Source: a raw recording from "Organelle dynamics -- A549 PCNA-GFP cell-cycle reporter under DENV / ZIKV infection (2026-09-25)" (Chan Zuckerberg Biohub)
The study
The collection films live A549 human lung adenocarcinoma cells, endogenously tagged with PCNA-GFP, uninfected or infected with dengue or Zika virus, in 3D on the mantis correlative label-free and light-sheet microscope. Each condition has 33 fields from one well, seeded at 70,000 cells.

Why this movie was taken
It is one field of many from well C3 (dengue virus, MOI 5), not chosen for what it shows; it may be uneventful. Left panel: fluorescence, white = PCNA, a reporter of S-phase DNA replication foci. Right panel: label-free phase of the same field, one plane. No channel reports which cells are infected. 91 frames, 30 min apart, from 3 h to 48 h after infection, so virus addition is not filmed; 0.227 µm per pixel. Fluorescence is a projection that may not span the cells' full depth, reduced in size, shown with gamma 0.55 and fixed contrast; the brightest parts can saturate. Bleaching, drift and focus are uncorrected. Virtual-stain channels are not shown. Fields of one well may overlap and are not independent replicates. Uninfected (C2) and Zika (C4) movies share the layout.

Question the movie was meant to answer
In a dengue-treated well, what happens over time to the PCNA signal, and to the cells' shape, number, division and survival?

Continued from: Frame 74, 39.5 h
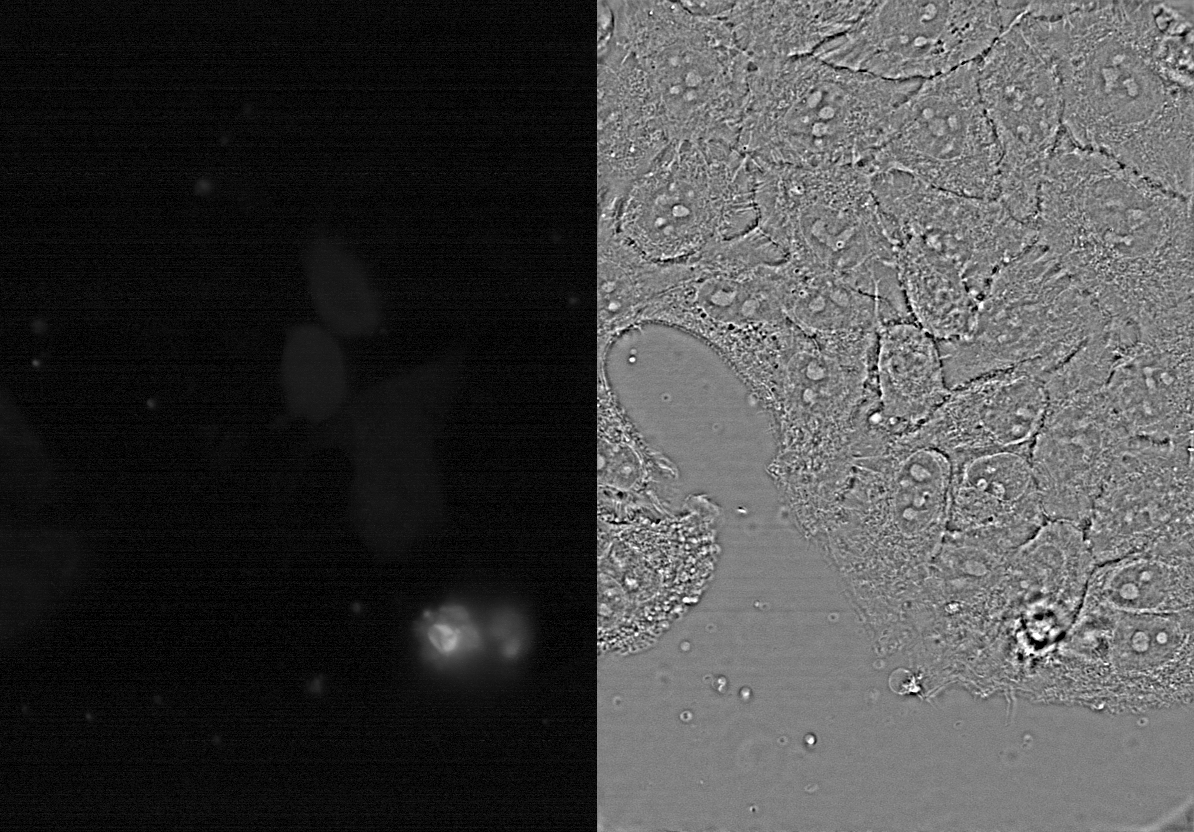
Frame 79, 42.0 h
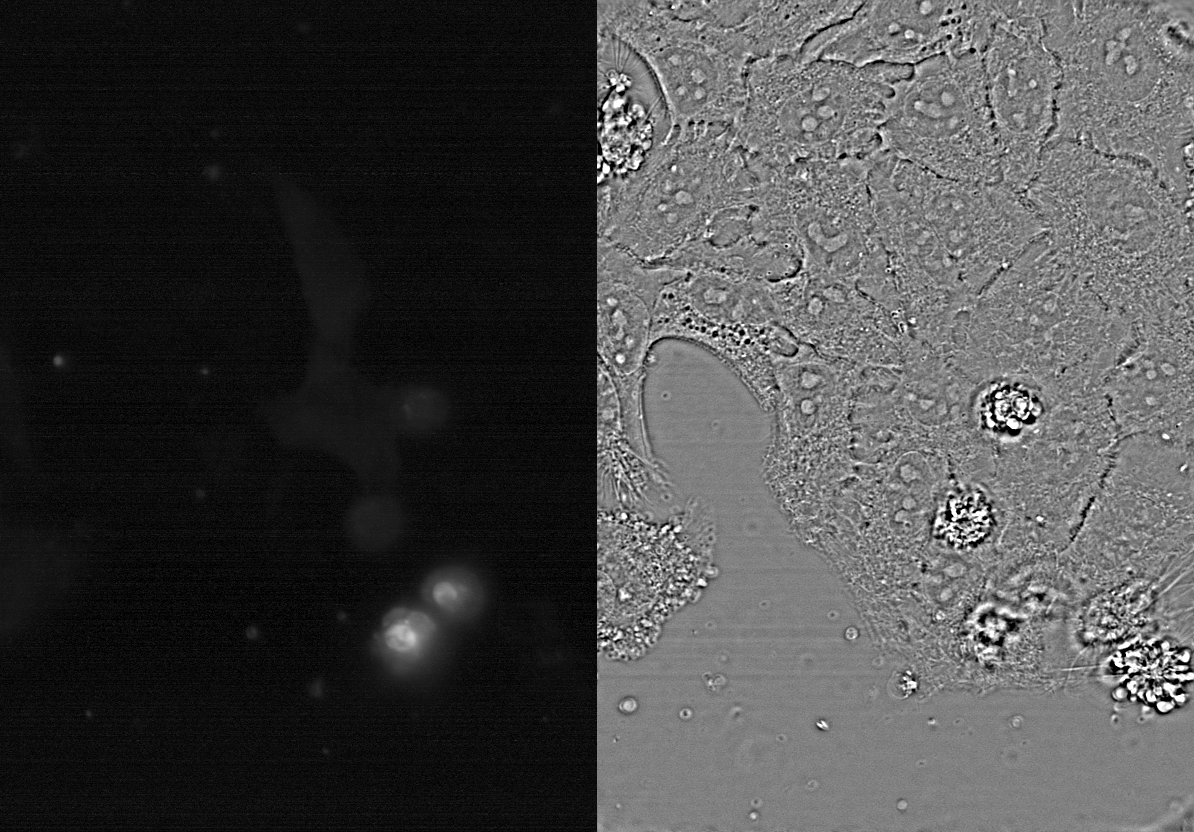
Death now spreads beyond the PCNA-bright cells, with at least five previously flat cells collapsing in about two hours, probably by apoptosis. The two faint sisters that were vacuolated until 38 h go first: the lower contracts and blebs at 40 h and the upper by 40.5 h, then both shrink into compact, dim bodies by 42 h. Their vacuoles had receded, so that swelling was an early sign of distress or a separate episode, not the final collapse itself. At the island's lower edge, two adjacent unlabelled cells follow at 41 and 41.5 h, and another collapses at the opposite edge of the field at 42 h, leaving retraction fibres. No plates or respreading suggest mitosis.

The faint pair can be followed back to one split at 6.5 h, and death times of sister cells are known to be correlated (PMC6303304, drug-treated leukaemia cells), so shared inherited state is a good candidate for their timing; the lower-edge pair's ancestry is unknown. Late dengue cytopathology is plausible, but so are accumulated stress and light; selective damage to PCNA-GFP-bright cells no longer suffices.

Most neighbours stay flat, the newly divided faint daughters respread normally, and a cell at the edge of the gap fills with small vesicles while remaining spread.

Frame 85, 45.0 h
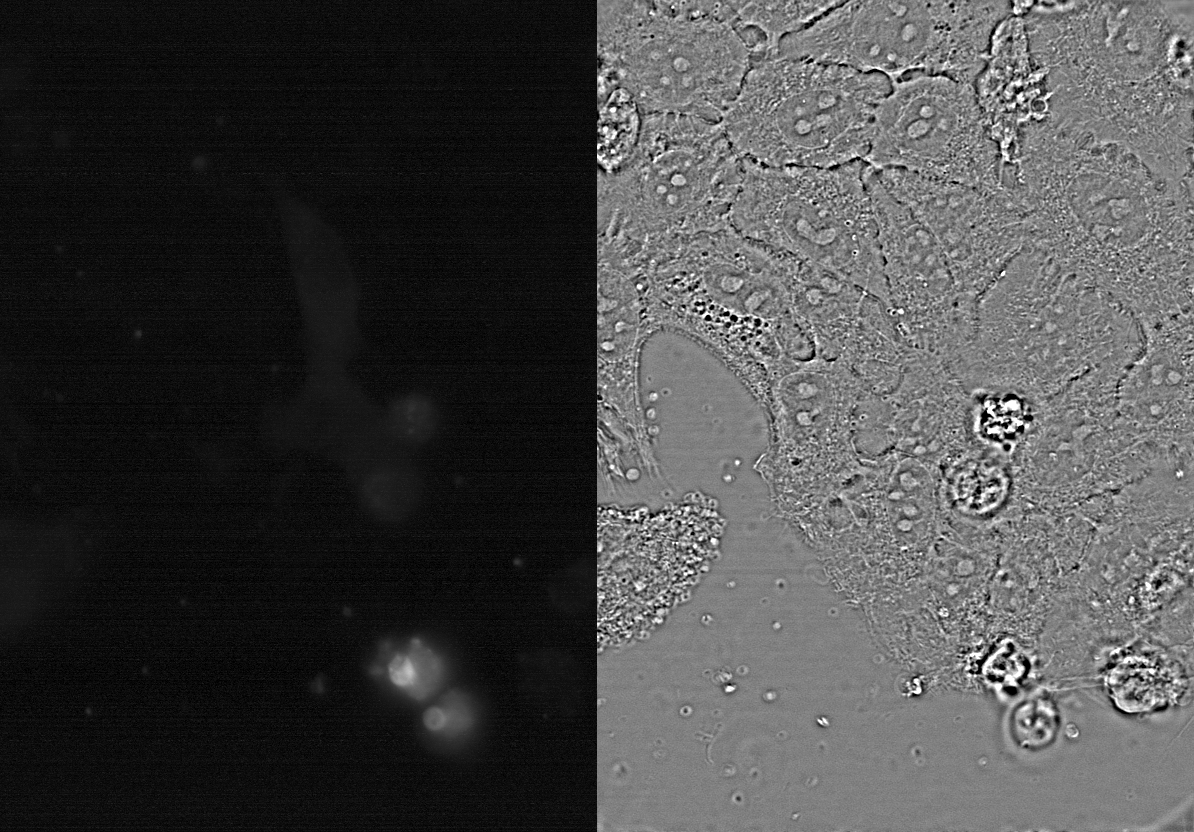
Death continues to spread, and the cells that collapsed earlier are advancing through it rather than recovering. In the upper island, a narrow flat cell turns rough at 44 h, contracts onto retraction fibres by 44.5 h and is a ragged, blebbing strip by 45 h. No plate or mitotic rounding is visible, so apoptosis is likely, though only an hour is on record. The two collapsed faint cells do not respread. The lower one loses its coarse blebs and becomes a rounder, better-bordered body by 45 h, possibly swelling toward secondary necrosis, and one of the collapsed cells at the island's lower edge rounds up similarly.

The survivors still behave as an epithelium: neighbours spread into the space left by the cell that collapsed at the opposite edge. The cell at the gap's edge packs more vesicles around its nucleus but stays flat, so this load is not yet lethal.

The right-hand PCNA-bright corpse swings around its sister into the open gap, probably loosely tethered and passively displaced. Its ring-like inclusion keeps a dimmer centre, perhaps PCNA around condensed chromatin. With no live PCNA-bright nucleus left, replication cannot be followed here.

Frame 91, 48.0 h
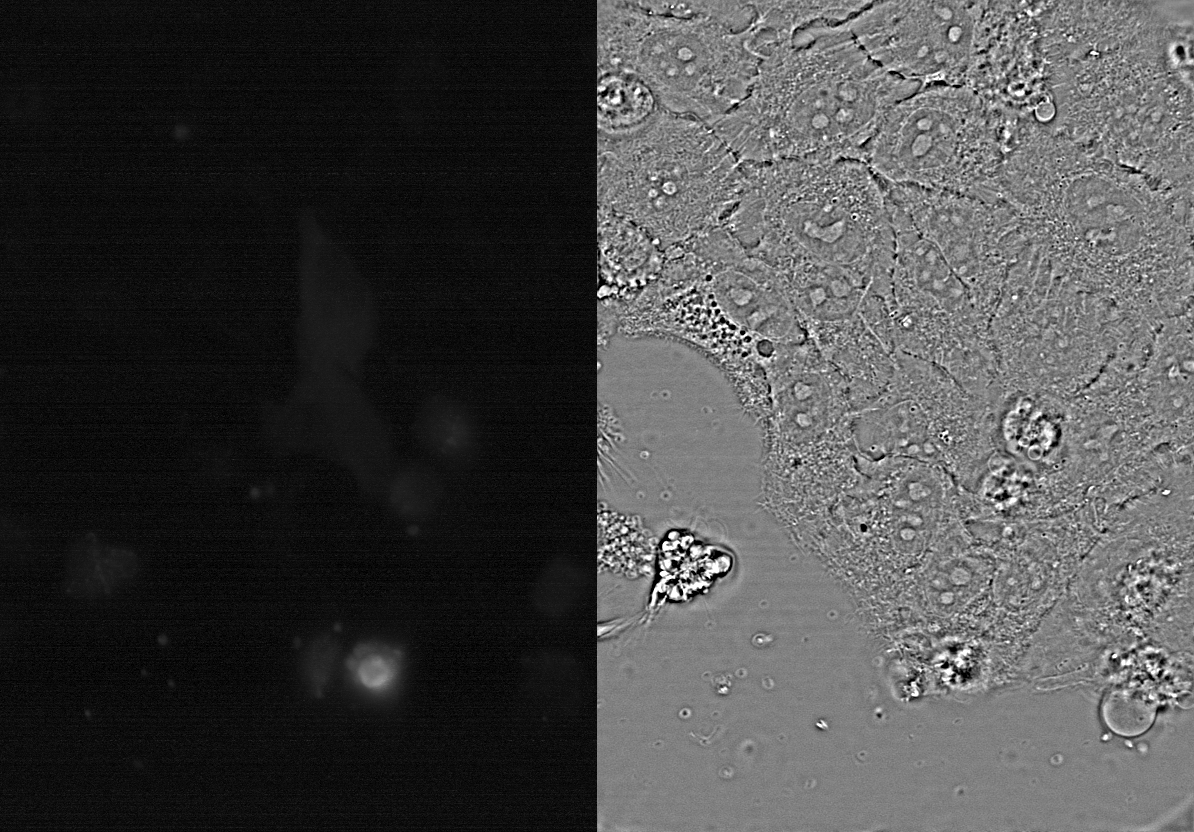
Dying cells are now progressing to late membrane failure. The ragged upper-island cell never respreads and pushes out a clear round bleb by 46 h, making its death more secure. A dead cell at the lower edge balloons a larger, smooth bleb from 45.5 h, fitting secondary necrosis as osmotic control fails. Across the gap, the long-blebbing lower cell contracts at 47 h and is a refractile mass on retraction fibres by 48 h, so its stress was probably terminal.

The right-hand PCNA corpse abruptly loses its haze and ring by 45.5 h, then appears intermittently as a dim remnant. Its signal fell as far at 39.5 h and recovered, so movement and focus could explain this, although it does not recover here and rupture with leakage is plausible.

Most neighbours remain spread, including the vesicle-filled cell at the gap's edge. One rounds at 46 h and is flat by 46.5 h, probably in mitosis; another at the island's edge rounds, then blebs at 48 h, with its fate open. Early replication and division looked normal here; later death could reflect dengue, but only control and infection-marked comparisons could show that.

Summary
PCNA is loaded at replication forks, so its foci trace S phase. It spreads through the nucleus in G2 and through the cell in mitosis. Two brightly labelled A549 cells showed this cycle. The lower one went from mid to late S phase (3-7 h), lost its foci by 7.5 h, reached metaphase at 9 h and had two daughter nuclei at 9.5 h. The upper one followed, losing its last specks by 13 h, reaching metaphase at 14 h and dividing by 14.5 h.

Their daughters fared worse. One lower daughter entered S phase by 14.5-15 h; its sister never formed foci and collapsed at 18.5 h. The replicating daughter lost its foci by about 21.5 h, did not visibly enter mitosis and rounded up dying at 25.5 h. One upper daughter collapsed at 23.5 h; the other left the field near 20 h. Unlabelled neighbours kept dividing and filling the open substrate. From 40 h, faint and unlabelled cells also collapsed, two of them after a transient bout of vacuolation, and some formed large blebs by 48 h, although most of the sheet stayed spread.

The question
The movie answers this partly. It describes PCNA, shape, division and survival, but cannot attribute changes to dengue because no infected cell is marked. PCNA passes from foci to dispersed mitotic signal (3, 9 h), then from new foci in one daughter (15 h) to compact remains (33.5, 48 h). Replication and division therefore continued after virus addition. Bright-cell deaths began at 18.5 h, and wider collapse came at 40-48 h. Three uninfected fields, viewed at intervals, stayed largely intact to 48 h with PCNA-bright cells still cycling and only scattered deaths, whereas two other fields of this dengue well also lost many cells. That fits late dengue cytopathology, but it is one well of each and light effects on infected cells remain open. The island grew into the gap while cells died, but net cell number was not measured. No PCNA-bright cell in view was left alive after 25.5 h to report later replication.

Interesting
1. Three tracked daughters of apparently normal mitoses developed lobed nuclei and died. Lobing is not specific to dengue: two uninfected sisters with lobed nuclei both entered S phase, then one died and one divided. Missegregation, inherited damage, light stress or infection could still decide the outcome. Vary light dose in uninfected cells, and track chromosomes, DNA damage and viral antigen.

2. Both mothers divided within about 1-2 h of losing their foci, close to the roughly 2 h G2 reported in HeLa (PMC3447815). The replicating daughter had foci for about 6.5 h, but they went from sharp to fine rather than from fine to coarse, and its nucleus then stayed smooth for about 3 h before death. It may have stalled in S phase or arrested in G2. I have low confidence: only one cell was followed, and focus varied. Shorter intervals, a G2 reporter and checkpoint inhibition would test this.

3. Two faint cells traced to one split at 6.5 h vacuolated together at 36-38 h, recovered in appearance, and collapsed within 30 minutes of each other at 40-40.5 h. An adjacent unlabelled pair did the same at 41-41.5 h without visible vacuoles. Sisters may share death-regulating proteins, or dying cells may affect neighbours. The timing is well supported, the mechanism is a guess. Lineage tracing with ER, caspase and infection reporters, plus single-cell ablation, could separate these.

